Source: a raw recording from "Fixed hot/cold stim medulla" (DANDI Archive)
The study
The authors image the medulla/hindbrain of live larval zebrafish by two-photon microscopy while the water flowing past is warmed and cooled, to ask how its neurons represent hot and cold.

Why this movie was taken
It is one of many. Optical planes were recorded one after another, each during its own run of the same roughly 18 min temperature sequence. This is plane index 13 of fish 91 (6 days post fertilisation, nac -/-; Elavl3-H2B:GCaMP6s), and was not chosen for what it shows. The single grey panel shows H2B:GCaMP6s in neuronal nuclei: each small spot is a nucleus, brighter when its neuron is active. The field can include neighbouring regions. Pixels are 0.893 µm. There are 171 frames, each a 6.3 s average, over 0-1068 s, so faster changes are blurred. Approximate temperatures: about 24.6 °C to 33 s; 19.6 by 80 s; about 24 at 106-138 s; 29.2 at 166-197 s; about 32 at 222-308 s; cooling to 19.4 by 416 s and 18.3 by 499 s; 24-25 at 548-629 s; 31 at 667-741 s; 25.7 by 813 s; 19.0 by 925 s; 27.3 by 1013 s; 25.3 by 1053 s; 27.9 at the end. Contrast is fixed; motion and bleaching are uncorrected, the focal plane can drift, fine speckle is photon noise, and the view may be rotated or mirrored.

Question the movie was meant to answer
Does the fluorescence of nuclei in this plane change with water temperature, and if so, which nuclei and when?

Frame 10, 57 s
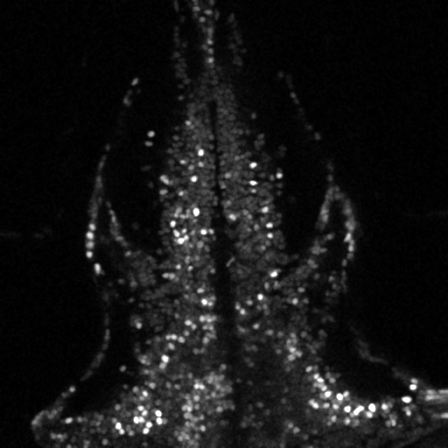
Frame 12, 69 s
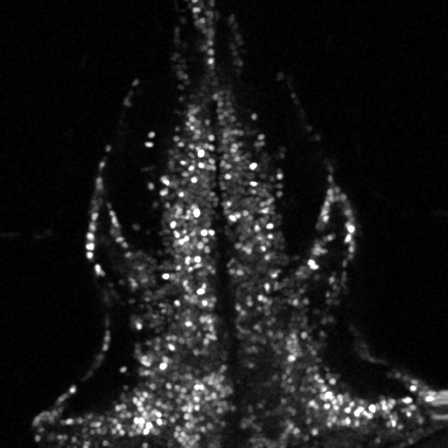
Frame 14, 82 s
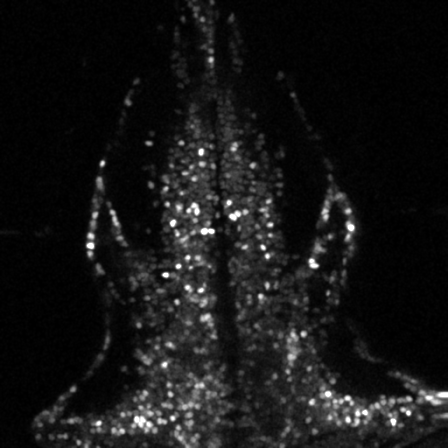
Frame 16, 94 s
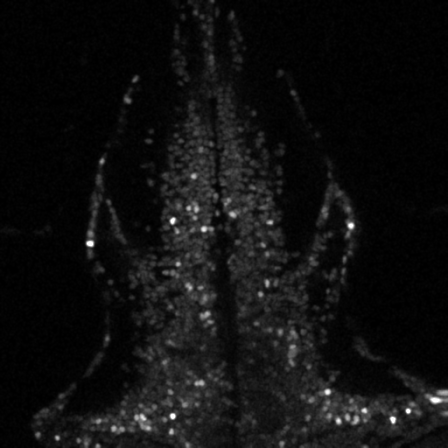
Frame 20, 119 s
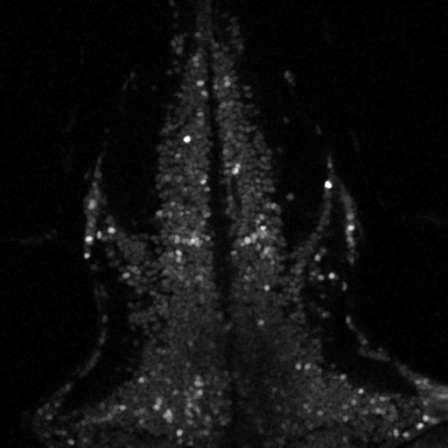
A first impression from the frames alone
The broad cold wave starts near the same water temperature despite different starting temperatures and times since cooling began. Seen: the steepest bilateral rise comes at 69 s, about 396 s and 898-905 s, each time near 21-22 °C. The ramps began near 25, 32 and 24 °C, and the second took about twice as long to get there. Many nuclei rise in place from dim but visible. A pure rate code, or integration of time since cooling began, would not predict this. Seen as well: most of the wave fades when fast cooling ends, although the water stays cold, so absolute cold alone fails too. Inference: these neurons may need both a falling-temperature signal and a permissive cold level, like an AND gate. Cold-triggered arousal with its own threshold is the main alternative.

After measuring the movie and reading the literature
Cold wave's onset shifts with starting temperature
In the hindbrain of a zebrafish larva, a broad response to cooling climbs most steeply near the same water temperature each time, but in most responding cells it begins about 2 degrees earlier when cooling starts from warm water, so it has no single fixed starting temperature.

What cannot be tested comes first. Tail movement was not recorded, so arousal cannot be excluded. Cooling rate was hardly varied, and one of three large coolings carries all the information on starting temperature.

The wave itself is seen. 56-66 % of 544 nuclei rise by more than 1 dF/F in each large cooling. There are no repeated frames, saturation is at most 0.4 % of pixels and drift is 1-3 pixels. It fades while the water stays cold, from 3.64 to 0.84 over 416-499 s.

The claim that it starts near one temperature is only half right. The steepest rise of the mean does come near 21 °C (20.8, 21.7, 21.0 °C), although half-rise takes 86 s in the second cooling and 27 s in the others. Elapsed time and size of drop alone fail. But onset moves: in 197 of 252 nuclei that cross the criterion in all three ramps, it is warmer when cooling starts from 32 °C, by a median 2.25 °C; 98 of 252 stay within 1.5 °C. Three other planes of the same fish agree (161 of 177, 193 of 211, 146 of 164). A second fish shows it weakly (74 of 115, median 0.5 °C). At 20.5 °C only 172 of 323 main-plane cells remain brighter in ramp 2, so the ramps nearly converge when deeply cold.

Could processing have made this? Averaging to 6.3 s frames costs about 0.65 °C, less than the shift in fish 91. A caption error of 2.8 °C in ramp 2 would be needed to cancel the shift of the mean. Focal drift would have to brighten cold cells while other nuclei dim (median -0.50 at 22 °C).

Mechanism is untested. An adapting cold input and a graded product of cooling rate and cold depth fit the population mean about equally (R2 0.92 and 0.94 in the main plane). On held-out ramps the product is better in three of five movies, including this one (0.92 against 0.86), and adaptation is better in two. Both can yield a shifted onset, so the shift does not refute the reader's conjunction. It does speak against a sharp permissive gate at 21-22 °C: in this fish the fitted product level is 28-29 °C. I prefer adaptation (45 %) over the product (35 %) only because adapting cold receptors are known.

The nearest opened result is mouse lamina I, where cold responses adapt to baseline yet follow end temperature; fly cold neurons have been modelled with an inactivating cold current. What is left as new is the same mixture in larval zebrafish hindbrain under slow cooling, shown clearly in one fish. Ramps with independent start, rate and end, plus tail recording, would decide.

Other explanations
(1) Cooling rate multiplied by cold depth, the reader's AND idea made graded: about 35 %. R2 0.94, 0.86, 0.92, 0.90, 0.80; held-out 0.92, 0.72, 0.83, 0.73, 0.64, the best of the three in three of five movies, including the main one. It also predicts the warm shift, through a slow rate filter, so the shift does not refute it. Against a gate at 21-22 °C: in fish 91 the fitted level is 28-29 °C, warmer than the ~24.5 °C start of ramps 1 and 3, so it is a graded product and not a permissive threshold.
(2) Level plus rate, added: about 5 %. Best held-out score in one plane (other4, 0.84), poor in others (0.51-0.72).
(3) Cold-triggered arousal or swimming: about 10 %. No tail record, so the deciding test cannot be run. Isolated bursts unrelated to deep cold occur in two other planes. Half-rise in ramp 1 is 21.6-21.7 °C in all four fish-91 planes, but spreads over 22.0-23.7 and 20.7-21.6 °C in ramps 2 and 3. A stimulus-locked reflex is not excluded.
(4) Focal drift or temperature acting on the indicator: under 5 % as main cause. Drift follows temperature. At matched 22 °C, nuclei classed neither cold nor warm are not brighter in ramp 2 in the main movie (median -0.50, 26 % above zero of 188), opposite to the cold cells.
(5) Pure level or pure rate: main-plane R2 0.57 and 0.61. But level alone reaches 0.81 with held-out 0.79 in one plane (other4), so it is rejected for the main plane, less firmly elsewhere.

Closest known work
Nearest: PMC8374708 (opened, passages), mouse lamina I projection neurons: cold responses adapt to baseline temperature, while response size and recruitment follow the absolute end temperature. Same: partial baseline adaptation, with convergence at the coldest temperatures. Differs: mouse spinal cord and fast skin ramps (2 °C/s in the protocol read). Left as new: the same mixture in larval zebrafish hindbrain with slow water cooling of about 0.1 °C/s, counted nucleus by nucleus. That text also reports that Ran et al. found spinal cold responses sensitive to change and not to absolute temperature (not opened).
PMC9358291 (opened, passages), Drosophila larval cold neurons: peak follows rate, steady firing follows level; modelled by a cold-activated, calcium-inactivated TRP current. Differs: first-order fly neurons; cooling at -0.1 °C/s gave no distinct peak, whereas here there is a peak.
PMC10624821 (opened, passages), Drosophila ON neurons coding rate independently of absolute temperature.
PMC12151342 (opened, term search), larval zebrafish thermal stimuli: hits for cold terms only in the references.
PMC7153793 (abstract), TRPM8 desensitisation.

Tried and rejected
First upward crossing: replaced by last crossing and matched-temperature brightness, since a longer ramp gives noise more chances. Cells chosen with ramp 2: rechosen without it. My earlier statement that the 31 to 26 °C cooling retraces ramp 2 is narrowed: at 26.2 °C, ramp 2 against that cooling is 0.38/0.74, 0.58/0.48, -0.09/0.48, 0.28/0.38 and 0.12/-0.06, so both are weak but they do not match in every movie. My earlier claim that sensor or filter lag cannot produce the shift is withdrawn: a slow rate filter does, in the product model. My first model grid stopped at 26 °C and penalised the product model; it was extended to 30 °C. Whether onset depends on rate could not be tested: the large ramps all run at 0.09-0.15 °C/s. Positive control: 62 of 544 nuclei rise in both warm-range coolings and 33 are warm-correlated.

